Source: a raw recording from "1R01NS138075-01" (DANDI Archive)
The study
Calcium activity of neurons in the anterior cingulate cortex was imaged in mice over five days of mirror exposure, alongside behavior data, to ask which circuit mechanisms underlie mirror-induced self-directed behavior.

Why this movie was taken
It is one of many recordings in that collection, not chosen for what it shows, and may be uneventful. It is a clip of deposited session 4 of mouse02, an adult C57BL/6J, freely moving with a head-mounted one-photon miniature microscope (Inscopix nVista). It starts about 14 min into a 31 min recording; when the mouse faced the mirror is not marked, and the behavior is not shown. GCaMP6f brightens as calcium rises in active neurons. Left: fluorescence at one fixed contrast. Right: the same field after light smoothing, with diffuse background and each pixel's median in this clip subtracted, so steady signal is removed and brighter means above that baseline. The clip runs 0 to 59.45 s in 171 frames, about 0.35 s apart, each averaging 7 raw frames (about 20 per second), so faster changes are blurred. No motion or bleaching correction was applied, so shifts of the tissue can mimic signal changes. Scale is not recorded; the picture may be rotated or mirrored.

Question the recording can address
Which places in the field change in brightness during this minute, when, and how are those changes related in time?

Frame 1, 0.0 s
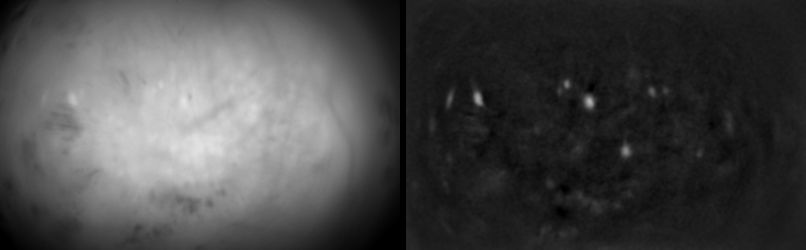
The anterior cingulate cortex is a midline frontal area where excitatory pyramidal cells and local inhibitory interneurons integrate inputs from thalamus, other cortex and limbic structures. In other work its activity has been tied to attention, affect and the monitoring of one's own actions, which is why it is examined here in mice exposed to a mirror. When a neuron fires, calcium enters through voltage-gated channels and binds GCaMP6f. The reporter brightens quickly, then fades over several hundred milliseconds or longer as calcium is cleared. In visual cortex, under typical population-imaging conditions, often fewer than 10% of isolated single spikes were detected with GCaMP6 [PMC8060029], so each flash here probably reports several spikes close together. The broad glow is probably out-of-focus neuropil and cells above and below the focal plane, and the dark streaks and patches are probably blood vessels absorbing light.

The network now looks sparsely active. A few compact, probably soma-sized sources stand above their own medians: two near the field centre, a smaller pair beside them, and elongated ones toward one edge, while most of the tissue stays near baseline. Their calcium may be decaying from firing before the clip began. The brightest central source has a dark neighbour, and similar dark patches lie by the vessels, so a small tissue shift could contribute to some of this signal.

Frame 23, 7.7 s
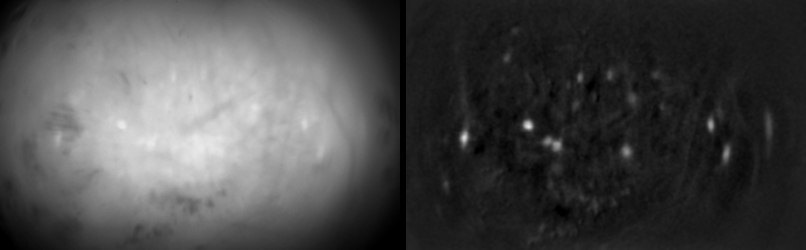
Different small sets of cingulate neurons take turns being active, so the network stays sparse while its active members change within seconds. One upper-central neuron dims over the first second, then surges from 1.4 s with a thin process above it, peaks near 2.1 s and fades over the next few seconds, as expected when a burst loads the cell with calcium that is then pumped out. Several cells elsewhere flare at 1.0 to 1.7 s, so a brief shared drive is possible. The brightest central cell at the start fades by about 3.8 s, but its dark neighbour persists, which weakens my earlier suggestion that tissue shift made that pair.

A cell below and to one side of it dims and brightens repeatedly, probably from separate bursts, although brightness alone cannot give spike counts. Activity is low near 3.8 s. A lower-central cell with a long straight process, probably a dendrite, is then dimly active near 5 s, and a lateral cell flashes at 5.9 s. By 7.7 s a new group is bright: a cell also seen at 2.4 s, an adjacent central pair, and sources near both sides. Shared input could explain this overlap, but so could chance. The stretched shapes at the edges are probably lens distortion rather than cell form.

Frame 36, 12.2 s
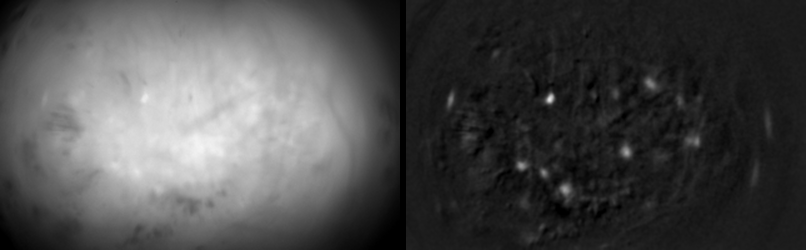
Cingulate activity keeps passing between small sets of cells, and two neighbours can separate in time. Of the central pair, one member surges at 8.4 s while the other fades; it is much dimmer by 9.1 s and nearly at baseline by 12.2 s. This fast rise and slower fall fits a burst followed by calcium clearance, and the split argues against shared motion or one blurred source.

Other neurons follow in turn: one toward the side peaks at 9.1 s, an upper-central one at 11.5 s, and another appears abruptly at 11.9 s and is brightest at 12.2 s. A cell beside the centre instead stays bright throughout, dipping near 10.8 s and recovering, so it probably keeps firing. This staggered order could reflect changing inputs with local inhibition, but one pass cannot show a repeatable sequence.

The lower-central source seen dimly near 5 s returns by 9.8 s, peaks near 11.5 s and persists, again with a thin straight process above it, so it is probably a pyramidal neuron with its apical dendrite. Vessel edges gain relief at the same time, but the tissue shifts by less than a tenth of a soma's width, too little to produce this signal.

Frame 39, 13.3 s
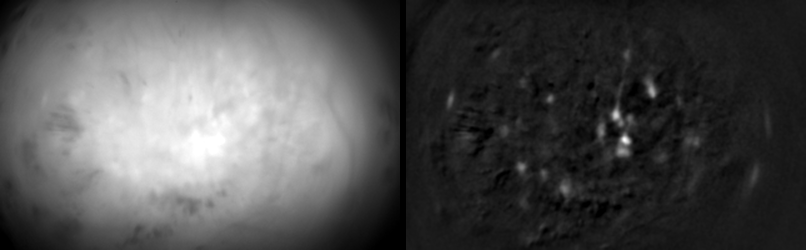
A local group of cingulate neurons near the field centre becomes active within about a second, in contrast to the scattered turn-taking before. At 12.6 s an elongated source and a neighbour touching the already active central cell brighten. By 12.9 s more sources join above them, and by 13.3 s the neighbour and an upper cell are brightest while the elongated source is already dimming. These different time courses argue against tissue shift as the main cause. Shared excitatory input or local recurrent connections could recruit such a group, but one event cannot separate these.

The upper cell now shows a thin process running toward a small bright spot further up. This is probably a dendrite, perhaps a pyramidal cell's apical dendrite, loaded with calcium as spikes spread back into it, though the spot could be another cell. The diffuse central glow rises too, suggesting out-of-focus cells or neuropil join in.

Meanwhile the brightest cell at 12.2 s fades over about a second, consistent with calcium clearance.

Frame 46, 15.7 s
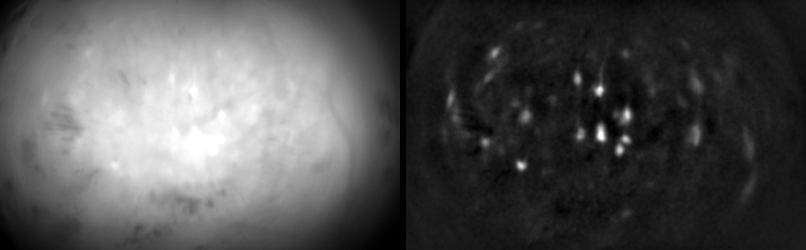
Cingulate activity broadens from the central group to cells across the field, while the group's own members hand over. The touching pair peaks in turn, upper member first and lower by 14.0 s, then both fade slowly. The elongated neuron, dimming at 13.3 s, fires again and is brightest near 15.0 s, a larger rise probably reflecting a stronger burst on top of residual calcium. The cell with the slanted process fades, and an immediate neighbour with its own process is bright by 14.7 s.

A lower cell to one side, which also fired at 12.6 s, brightens sharply by 14.7 s. Two upper-central cells and one below appear at 15.4 s, and one of the upper pair strengthens by 15.7 s with a process. Several processes now run roughly parallel, supporting apical dendrites of aligned pyramidal cells.

The lower-central source fades smoothly to near baseline by 15.0 s, as calcium clearance predicts. Vessel relief lessens meanwhile, but the tissue moves far less than a soma's width, so shift explains neither that fading nor the new cells. Real activity is favoured, perhaps from broader shared input.

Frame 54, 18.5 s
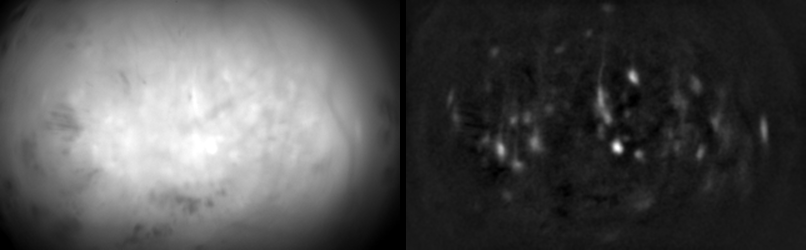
Cingulate activity now resets: the broad group at 15.7 s fades largely together, and by 18.5 s a different set has replaced it. The elongated central neuron stays bright to 16.1 s, then declines over about two seconds, and the upper-central cells fade too, fitting calcium clearance after their bursts. The lower cell of the touching pair does the opposite: it brightens again at 16.1 s and stays bright to the end while its partner dims, so it probably keeps firing.

Lateral cells become active from 17.5 s, an upper-central cell is brightest at 18.2 s. A cell just above the fading elongated one appears at 17.8 s, and by 18.5 s a long process brightens above it, probably an apical dendrite filling with calcium, although a second overlapping cell could add to it.

The new source at the far edge lies beside a darkening vessel border, so tissue shift may explain it. Motion cannot easily explain the opposite changes in central neighbours. A shift in input is one possible cause of this turnover.

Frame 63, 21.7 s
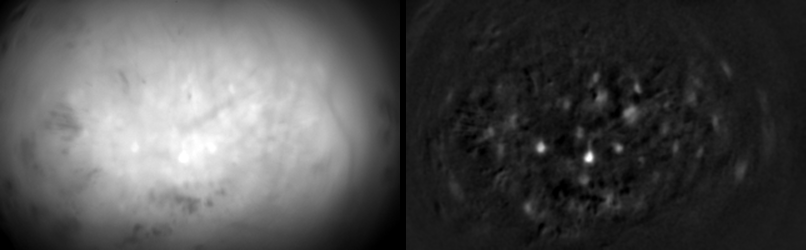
Cingulate activity thins from the scattered set at 18.5 s to a few strongly active neurons, with the leading cells replaced one by one. The upper-central cell with the long process peaks at 18.9 to 19.2 s as a compact, soma-like body, supporting an apical dendrite leaving a pyramidal cell. It then fades within about a second and a half, and a weaker rise at about 21.0 s suggests a second burst there.

The persistent central cell peaks near 19.6 s, then declines slowly, so its firing has probably slackened. A neighbour below and to one side appears at 20.6 s and is brightest at 21.3 to 21.7 s, with a thin process above it. One cell toward the side brightens by 20.3 s and is brighter still at 21.3 s, while most lateral cells fade.

Vessel relief strengthens from 18.9 s, so the tissue has probably shifted; the faint texture and dark patches are unreliable. The opposite trends of the two central neighbours still favour separate neuronal activity. The broad source appearing at 21.7 s may be an out-of-focus cell.

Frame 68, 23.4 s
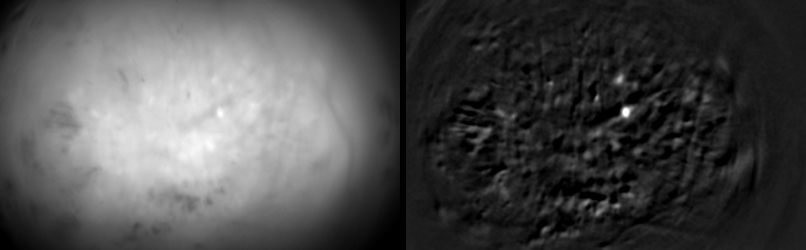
Cingulate activity narrows from several cells to one dominant neuron beside the oblique vessel, with brief bursts elsewhere. The central cell with the thin process and the bright cell to its side both decline from 21.7 s and are faint or near baseline by 23.4 s, consistent with calcium clearance after firing stops. The broad source at 21.7 s becomes compact by 22.4 s and stays bright, so it is probably a neuron firing repeatedly; an out-of-focus cell now looks less likely, unless the focus itself shifted.

A lateral cell brightens at 22.0 s, peaks around 22.4 to 22.7 s and fades. An upper-central cell flashes at 22.7 s and is nearly gone by 23.4 s, and another appears above the dominant neuron by 23.1 s.

Vessel relief jumps across the field at 22.4 s, so the tissue probably moved, which may exaggerate the simultaneous loss of far-lateral sources. The relief then stays fairly steady, so the later, separately timed flashes more likely reflect neuronal activity.

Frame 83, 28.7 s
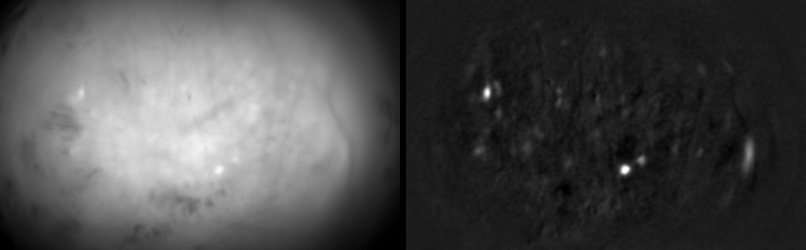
Cingulate activity switches from one dominant neuron to a field-wide group, then thins again. By 24.5 s about a dozen cells, from one side to the far edge, are bright together, including a new cell touching the fading dominant one. Most dim in parallel over the next three to four seconds, as expected if they fired within about a second and then cleared calcium. Shared excitatory input could synchronize such distant cells, though a cluster of this size could also arise by chance. The tissue slides back toward its usual position as they appear, which may affect the apparent onset of faint sources. The strongest lateral cells rise and fade in the same way once that shift is allowed for, favouring neuronal calcium.

Other cells follow their own timing. An upper-central pair brightens by 25.2 s; as it fades, a separate cell just above one member surges at 26.6 to 26.9 s with a long, probably dendritic process, then fades. A lower-central neuron brightens from 26.9 s, dips near 28.3 s and surges again at 28.7 s, when a neighbour active around 25 s brightens again. A lateral cell builds to 28.7 s. The stretched source at the far edge grows beside a vessel border, so tissue shift may contribute there.

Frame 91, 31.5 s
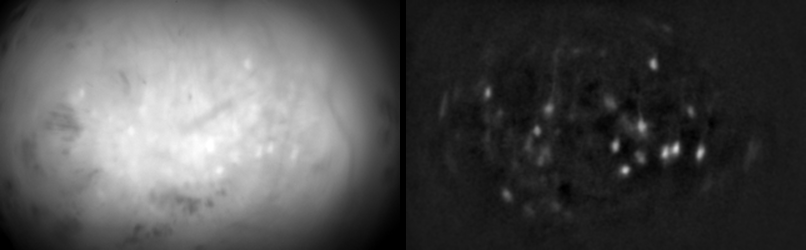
Cingulate activity passes from two strongly firing neurons to a broad group recruited in steps over about two seconds. The lower-central neuron is brightest around 29.0 s and then declines slowly, as does the bright lateral cell, fitting calcium clearance as firing slackens. The lower-central cell's neighbour fades by 30.4 s but brightens again at 31.1 s, so the two probably fire separately.

New cells join from 29.7 s, including a soft-edged central source that is probably an out-of-focus neuron. A cell toward the side strengthens through 30.4 s, and its touching partner follows by 31.1 s together with a compact cell further out. The same two sites brightened together near 19.4 and 24.8 s, so they probably share input, unless both carry signal from one neuron. Two more central cells appear by 31.5 s, one with a thin, probably dendritic process. The staggered build-up suggests successive inputs or local excitation, though one event cannot tell which.

Vessel relief peaks at 29.0 s and is nearly flat by 29.7 s, before most of these rises, favouring real activity. The far-edge source outlasts that relief and fades gradually, weakening my tissue-shift explanation there.

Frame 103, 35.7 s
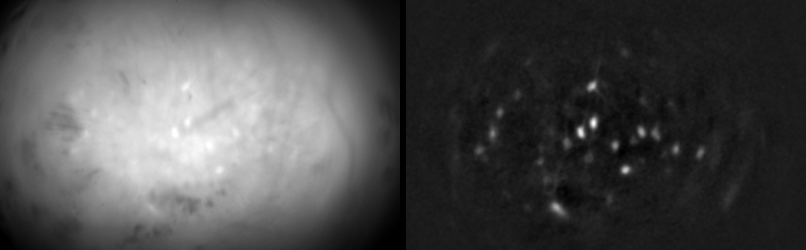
The cingulate's broad recruitment at 31.5 s gives way to four strongly active central neurons, which peak close together and then hand over to neighbours. The cell with the thin process is already strong at 32.2 s, when a second elongated cell with its own process joins. Two upper-central cells bright at that time fade over the next second or so. A central cell and the one below it surge by 33.6 s, and the second process-bearing cell stays at its brightest from 34.3 to 35.0 s. Different rise times argue against shared motion; overlapping input or local excitation could link them. The two lateral sites that fired together before do so again at 33.6 s.

All four then decline, fitting calcium clearance, while a neighbour of the second cell strengthens from 34.3 s to 35.7 s. A lateral pair on the opposite side flashes at 34.3 s and dims by 35.0 s. At 35.7 s an upper-central cell lights up with fine, diverging, probably dendritic processes.

The elongated lower source rises at 32.2 s, is faint by 33.6 s and returns at 35.7 s. The tissue stays nearly still throughout, so repeated bursts are more likely than movement, despite its dark neighbour.

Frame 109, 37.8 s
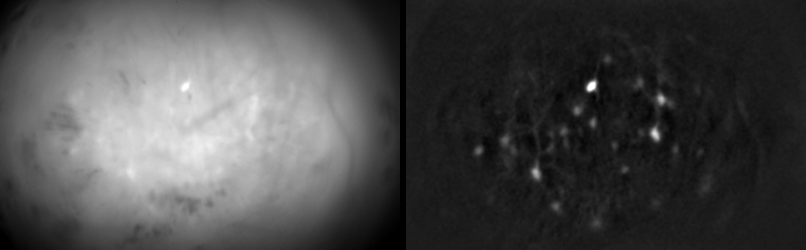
Cingulate activity passes from the fading central group to a few strongly firing cells. The four central neurons and several side cells dim steadily from 35.7 s, fitting calcium clearance. The upper-central cell instead dips slightly at 36.4 s, surges from 36.7 s and is still very bright at 37.8 s, probably because repeated bursts add calcium faster than it is cleared.

Neighbours again separate in time. In the pair to one side, one member brightens from 36.7 s while its partner fades. Higher up, one cell flashes near 36.4 s and fades before the cell beside it becomes bright at 37.8 s. A central cell below the dominant one peaks at 37.4 s, and lateral cells peak near 37.1 s. A lower cell emerges at 37.4 s and by 37.8 s shows a forked process, probably a branching apical dendrite filling with calcium. Local inhibition or changing input could produce such handovers.

The elongated lower source outlasts its dark neighbour and fades gradually, as calcium clearance predicts.

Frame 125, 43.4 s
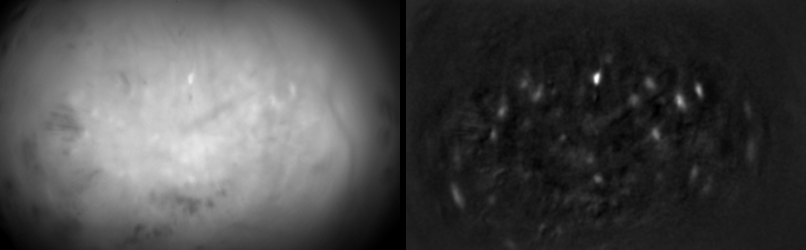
Cingulate activity passes from a few strong central neurons to a weaker, more scattered set. The lower cell with the forked process peaks near 38.8 s, as does the cell below the fading upper-central one. As the lower cell dims, a touching neighbour appears by 39.5 s, and the two then fade together over about three seconds.

Also by 39.5 s, a lower-central neuron lights up with a hazy, probably dendritic streak above it. It stays very bright at 40.6 s, then declines slowly to 43.4 s, fitting calcium clearance after strong firing. A lateral cell bright at 38.8 s surges again around 41.6 s, probably from a second burst, and its neighbour strengthens by 43.4 s.

A cell just above the former dominant one brightens at 40.6 s, nearly vanishes and returns strongly at 43.4 s. Nearby cells hold position from 38.8 to 40.6 s, so this is probably a separate neuron. Vessel relief grows by 43.4 s, so tissue shift may enhance some faint sources then.

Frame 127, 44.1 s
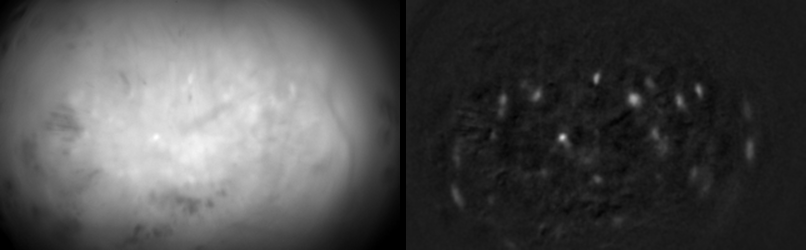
Cingulate activity hands over within about 0.7 s from the upper-central neuron to two cells nearer the middle. The upper-central cell dims steadily while the dark spot beneath it stays in place, so calcium clearance after its burst is a better explanation than tissue movement. A central cell, only faint at 43.4 s, brightens at each step and is the strongest by 44.1 s, with a short extension that may be a dendrite or a dim neighbour. This suggests that spikes are still adding calcium faster than it is removed. A rounder cell at the end of the oblique vessel rises alongside it; the vessel darkens slightly, but a compact spot also appears in the raw fluorescence, favouring real activity.

Toward one side, a cell touching an already active one brightens at 43.7 s and then weakens, while the bright pair on the opposite side fades. Such opposite trends argue against one global shift. The far-edge source also brightens, though its vessel border leaves movement possible.

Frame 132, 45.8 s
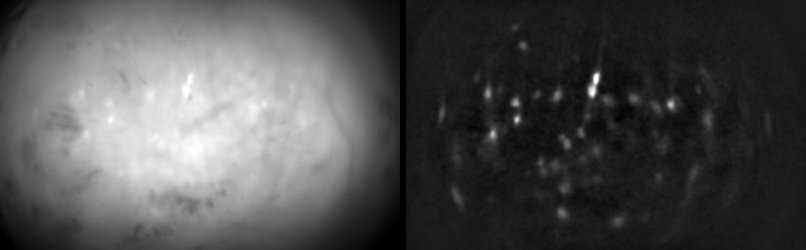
The cingulate network moves from a few active cells to broad recruitment, building over about a second. The central cell's short extension at 44.1 s becomes a bright, separate body by 44.4 s, so it was more likely a dim neighbour than a dendrite; a faint process, probably dendritic, then rises above it. The pair fades together to 45.8 s, as calcium clearance would predict, and a cell below flashes at 44.4 s and dims too.

The upper-central neuron reverses its decline at 44.8 s and is very bright from 45.1 s, probably from a new burst, with a thin process above. A touching cell below it follows at 45.5 s and surges by 45.8 s. Toward one side, three cells appear at 45.1 s and strengthen, and the lower of two neighbours overtakes the upper.

By 45.8 s a loose lower-central group and more lateral cells join. Successive inputs or local excitation could produce these steps. Vessel relief flattens meanwhile, so tissue shift may affect faint sources, but the strongest cells also brighten in raw fluorescence.

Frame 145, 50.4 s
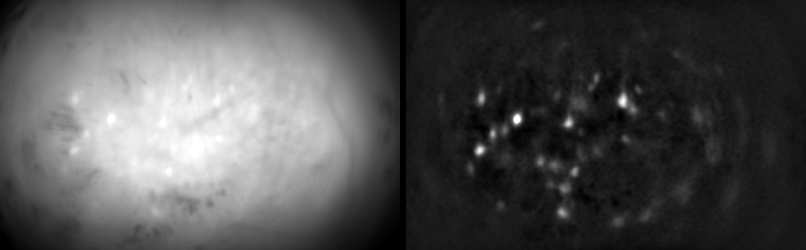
The broad recruitment at 45.8 s gives way to a handover through central neurons, then to a new lateral group. The upper-central pair separates again: the lower member fades by 48.3 s while the upper stays bright to about 49.0 s, then dims, fitting separate firing followed by calcium clearance.

Below them, a column of cells is active in overlapping turns. One cell brightens at 46.5 s, falls to about half by 47.6 s and surges higher at 48.3 s before dimming from 49.0 s, so it probably bursts twice; sources beneath it peak near 47.2 and 48.3 s, and a lower cell flashes at 49.7 s, then weakens. Across from the column, one cell fades from 48.3 s as its neighbour becomes strong by 49.7 s. Another central cell with a faint, probably dendritic process builds to 50.4 s.

Toward one side, a cell active until 47.2 s dims steadily to less than half by 49.0 s and returns strongly by 49.7 s, probably from a new burst, when several neighbours join it. Shared input could explain that clustering. Background texture increases at 48.3 s, so some tissue shift is possible, but the column cells' different timing favours real activity.

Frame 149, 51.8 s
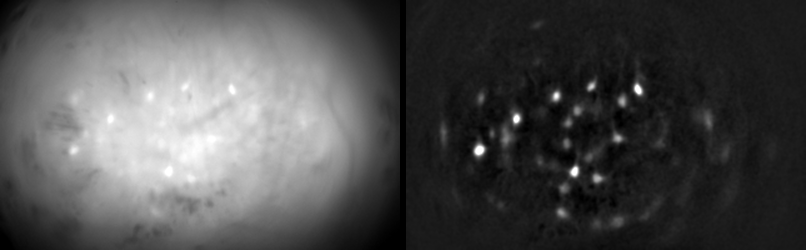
Cingulate activity spreads in two waves within about 1.4 s, first through upper-central neurons and then to cells further over and below. At 50.7 s two upper-central cells rise, one with a slanted, probably dendritic process. Both are strong by 51.1 s and slightly dimmer by 51.8 s. A central column cell also peaks near 51.1 s.

From 51.4 s a second set follows. A cell beyond the upper pair surges, a star-shaped cell gains a thin process above it, and a lower cell appears. The small lower-central neuron beside that cell fades to 51.1 s, then becomes very bright by 51.8 s, so a new burst probably interrupted calcium clearance. Meanwhile the two central cells bright at 50.4 s decline.

Successive inputs or local excitation could produce this order, though one pass cannot show a repeatable sequence. The cells hold position while rising and falling separately, and several brighten in raw fluorescence, favouring neuronal activity over tissue shift. The lateral group thins to two persistently bright cells, suggesting continued firing.

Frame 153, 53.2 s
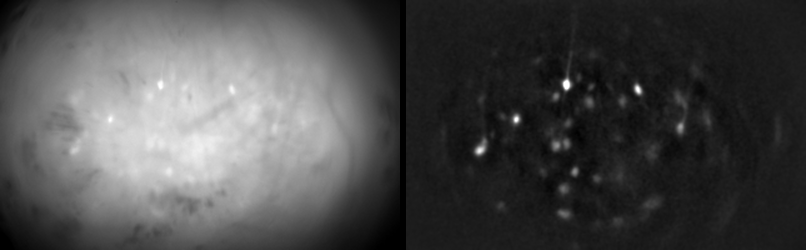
Cingulate activity contracts as the second wave fades, while one upper-central neuron fires strongly. Absent at 52.1 s, that cell emerges at 52.5 s and is the field's brightest central source by 53.2 s. Its long straight process strengthens with the soma from 52.8 s, probably because back-propagating spikes load an apical dendrite with calcium.

The star-shaped cell is nearly at baseline by 53.2 s, and the lower-central neuron and its neighbour decline steadily, fitting calcium clearance. The cell beyond the upper pair dims only late, so it probably fired longer.

In the central column, a cell appears at 52.1 s, peaks near 52.5 s with a slanted process and weakens, while its touching neighbour dips and then recovers, suggesting separate bursts. A soft-edged cell above peaks near 52.8 s, and a lateral cell with a process rises from then. Vessel relief flattens by 52.5 s, so tissue shift may affect faint sources, but the steadily positioned cells' opposing changes favour neuronal activity.

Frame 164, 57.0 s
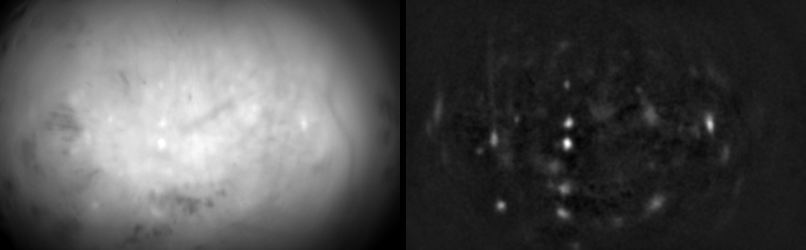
Activity passes from the upper-central neuron to two cells in the central column, while most of the field quietens. The upper-central neuron peaks near 53.5 s, then dims steadily and loses its visible process within about a second and a half, fitting calcium clearance. One member of the touching column pair surges by 53.9 s with a slanted, probably dendritic process, while its partner fades. It dips, then brightens again at 55.6 s, so it probably bursts twice. A cell just above becomes a compact body by 54.9 s and peaks near 55.6 s. It sits where the cell active at 50.4 s was, so it is a second neuron rather than part of that process. A small neighbour flashes with it and is nearly gone by 56.3 s.

On one side, a far-lateral cell is bright to 55.3 s, then fades as another surges by 57.0 s. Across the field, a lateral cell brightens by 57.0 s with a long process, probably an apical dendrite. Faint background texture increases then, so the two new hazy sources could reflect out-of-focus cells or tissue movement.

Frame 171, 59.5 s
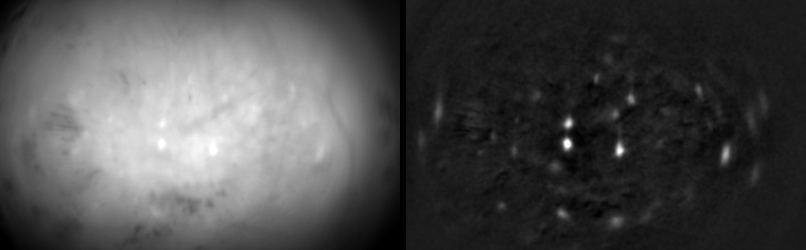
Activity shifts from lateral neurons to the middle of the cingulate field, where a new cell fires strongly. Only faint at 58.1 s, this cell is very bright by 58.8 s, also in raw fluorescence. By 59.1 s it has a straight process above and fine ones at its base, probably apical and basal dendrites of a pyramidal cell filling with calcium.

Just above, one of the hazy sources at 57.0 s gives way to a compact cell with a process by 57.7 s, suggesting a neuron there. It is brightest at 58.4 s, then fades as a neighbour lights up at 59.5 s. An upper-central cell flashes at 58.4 to 58.8 s.

The lower column cell stays bright while its partner dips around 58.1 s and recovers, again fitting separate bursts. The lateral cells bright at 57.0 s fade as calcium clears, and the far-lateral cell active at 55.3 s surges again by 59.5 s. The long lateral process vanishes as vessel relief strengthens at 57.7 s, so tissue shift may contribute there, but opposite changes in steady neighbours favour neuronal turn-taking.

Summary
Cingulate neurons fire in bursts. Calcium enters and GCaMP6f brightens, then typically falls to half in about 1.4 s as calcium is cleared and firing wanes. On average about a tenth of the 71 sites measured away from the edges were active at once, at most 23% (52.1 s), and membership changed within seconds. Activity was sparsest in the first 12 s and highest in the last 12 s, a larger swing than independently firing cells would give, so a common drive probably rose and fell. A central group joined at 12.6 to 13.3 s, recruitment spread by 15.7 s and a different set replaced it by 18.5 s. One neuron dominated at 23.4 s, then about a dozen distant cells were bright together by 24.5 s. Broader groups built up to 31.5 s and 45.8 s, with strong central firing at 33.6 to 35.0 s. Later activity passed through upper-central neurons (53.2 s), a central column (55.6 s) and a new central cell (58.8 s). Thin processes above many active somata are probably dendrites of pyramidal cells. Shared input, local excitation and inhibition could all shape these patterns; the movie cannot separate them.

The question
Partly answered. Compact, probably somatic sources brightened across the centre, both sides and the lower field, mostly for seconds. Some brightened nearly together (24.5 s), some in a staggered build-up (29.7 to 31.5 s; 44.4 to 45.8 s), and some neighbours handed over (43.4 to 44.1 s; 57.0 to 59.5 s). Even the densest onset cluster, near 45.5 s, was no denser than independent shuffling of the same cells' timing can produce, so exact synchrony is unproven although the slower co-fluctuation is real. The most reliable relation is two lateral sites that brightened together in all four of their large events (near 19.4, 24.8, 31.8 and 33.6 s). The tissue moved little, apart from a slide of roughly a quarter of a soma's width at 22.4 to 23.4 s, and bright central cells keep their time courses once it is allowed for. Edge, vessel-border and faint sources remain uncertain. The 0.35 s sampling hides faster order, one pass cannot prove a repeated sequence, and no link to mirror behaviour can be drawn.

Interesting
1. Broad groups at 15.7, 24.5 and 45.8 s appeared as vessel relief lessened, which might suggest that movement recruits or reveals cells. Across the minute the number of active cells did not follow tissue displacement beyond chance, and no consistent link appeared in three other recordings. I am fairly sure tissue shift does not create the bursts; whether arousal or movement of the mouse drives them is unknown. Align the recording with head acceleration, video and pupil size.

2. Neighbouring cells visibly took turns (8.4 to 9.1 s; 36.7 s; 53.9 s). Individual splits are clear, but across all close pairs the average correlation was at chance. The slight excess of opposed pairs disappears when background is removed over a wider area, because a bright cell's subtraction darkens its surround. These data therefore do not show that local inhibition enforces turn-taking. Test with demixed single-cell traces, then silence interneurons.

3. The two lateral sites rose and fell almost identically (correlation 0.97, above what shuffled timing gave for any pair). They may be two pyramidal cells sharing strong input, or one neuron's signal appearing at two places. Confidence in the co-activity is high, in its cause low. Test across the full session, then resolve the two bodies with two-photon imaging.

